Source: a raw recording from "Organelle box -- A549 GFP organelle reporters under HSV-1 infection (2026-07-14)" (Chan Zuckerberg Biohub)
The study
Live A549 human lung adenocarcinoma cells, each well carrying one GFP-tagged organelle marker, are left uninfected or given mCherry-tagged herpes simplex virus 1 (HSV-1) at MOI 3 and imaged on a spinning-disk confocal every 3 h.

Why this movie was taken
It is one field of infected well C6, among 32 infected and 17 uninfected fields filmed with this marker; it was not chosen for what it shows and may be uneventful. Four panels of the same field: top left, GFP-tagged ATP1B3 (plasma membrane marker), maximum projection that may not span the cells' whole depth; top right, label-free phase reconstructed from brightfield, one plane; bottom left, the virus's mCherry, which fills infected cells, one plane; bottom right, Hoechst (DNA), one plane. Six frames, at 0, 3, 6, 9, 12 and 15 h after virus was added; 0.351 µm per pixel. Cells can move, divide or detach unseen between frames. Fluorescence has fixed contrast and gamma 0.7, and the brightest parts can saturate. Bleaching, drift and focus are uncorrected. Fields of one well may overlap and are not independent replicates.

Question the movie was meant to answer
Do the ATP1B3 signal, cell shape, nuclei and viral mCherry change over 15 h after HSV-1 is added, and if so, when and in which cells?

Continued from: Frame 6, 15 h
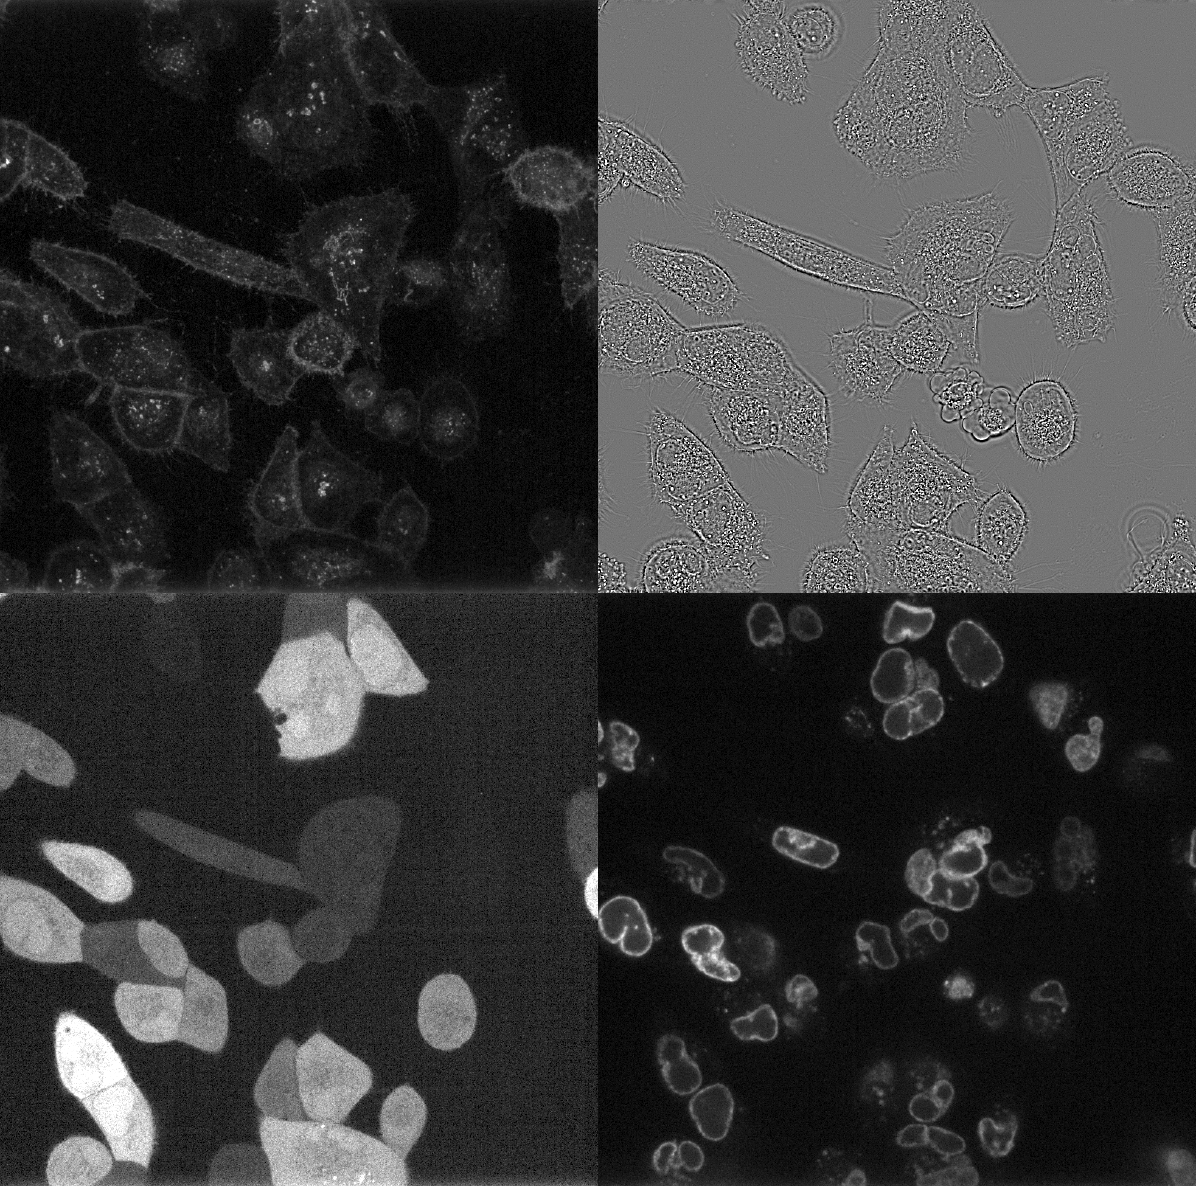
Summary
A549 cells hold a sheet together through cell-cell contacts, and the Na,K-ATPase in their membranes sustains ion gradients and volume. ATP1B3 marks that membrane and an intracellular punctate pool. HSV-1 redirects the nucleus to viral transcription and DNA replication.

At 0 h the cells were spread and connected, some already with several or lobed nuclei. By 3 h contacts had shifted and bright borders weakened. By 6 h many cells had retracted, although only about three carried viral mCherry. Expression then reached about 13 cells at 9 h, 22 at 12 h and 29 at 15 h, with staggered onset and unequal rises. Rimmed, dark-centred nuclei appeared at 6 h and became the rule in positive cells, probably because replication compartments displaced chromatin. ATP1B3 dimmed overall but persisted at surfaces, some contacts and coarse or tubular internal structures. Sharp mCherry steps between neighbours argue against widespread fusion, but two groups probably fused locally. Two cells blebbed without detectable mCherry; several right-hand cells stayed negative throughout.

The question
The movie answers largely, once set beside uninfected fields. All four features change. Viral mCherry is absent at 0 and 3 h, faint at 6 h, then increases in most positive cells through 15 h. Chromatin rims appear in about 30% of nuclei at 6 h and in most positive cells from 9 h; uninfected nuclei almost never show them. Cell cover falls from about 88% of the field to 44%, mostly after 3 h, in mCherry-negative as well as positive cells, whereas three uninfected fields closed their gaps and reached at least 94%. ATP1B3 loses bright borders by 3–6 h, but uninfected cells lose many too. Its later dimming, to about 30% of the start, exceeds the fall to 60–85% in uninfected fields, and tubular or coarse internal structures appear in some infected cells from 6 h.

Infection therefore best explains the nuclear changes, the retraction and much of the late ATP1B3 dimming. It does not explain the early border loss. Because negative cells dim and retract too, these effects cannot be tied to reporter level cell by cell, and part of the dimming may still be bleaching or focus.

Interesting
1. Chromatin rims precede visible mCherry: nearly all cells rimmed without reporter at 6 h were positive by 9 h, and most of those at 9 h were positive by 12 h. Nuclear takeover, probably including viral DNA replication, may therefore outrun this reporter's detection. Confidence is moderate to high for the order, moderate for the cause. Imaging every 15 minutes with an ICP8 or viral-DNA label, with and without a viral polymerase inhibitor, would test it.

2. ATP1B3 forms partly tubular perinuclear structures in the first upper positive cell at 6 h, the brightest lower-left cell at 9 h and the central multinucleate group at 15 h, and coarse puncta in the broad upper cell from 12 h. Two uninfected fields examined closely at 6 and 15 h showed round puncta or diffuse perinuclear signal instead. In other cells HSV-1 gathers early endosomes around the Golgi region, then fragments the Golgi (PMC7948757), so pump subunits may be rerouted. Confidence is low to moderate, since few cells show it. Co-staining for Golgi, recycling-endosome and lysosome markers, plus surface-labelled ATP1B3 chase, would distinguish retrieval from blocked export.

3. Blebbing cells with condensed chromatin lack detectable mCherry. They could reflect abortive infection, bystander death or unrelated death. Confidence is high that they are deteriorating, low about the cause. Caspase reporters, viral RNA detection and uninfected death rates would separate these.

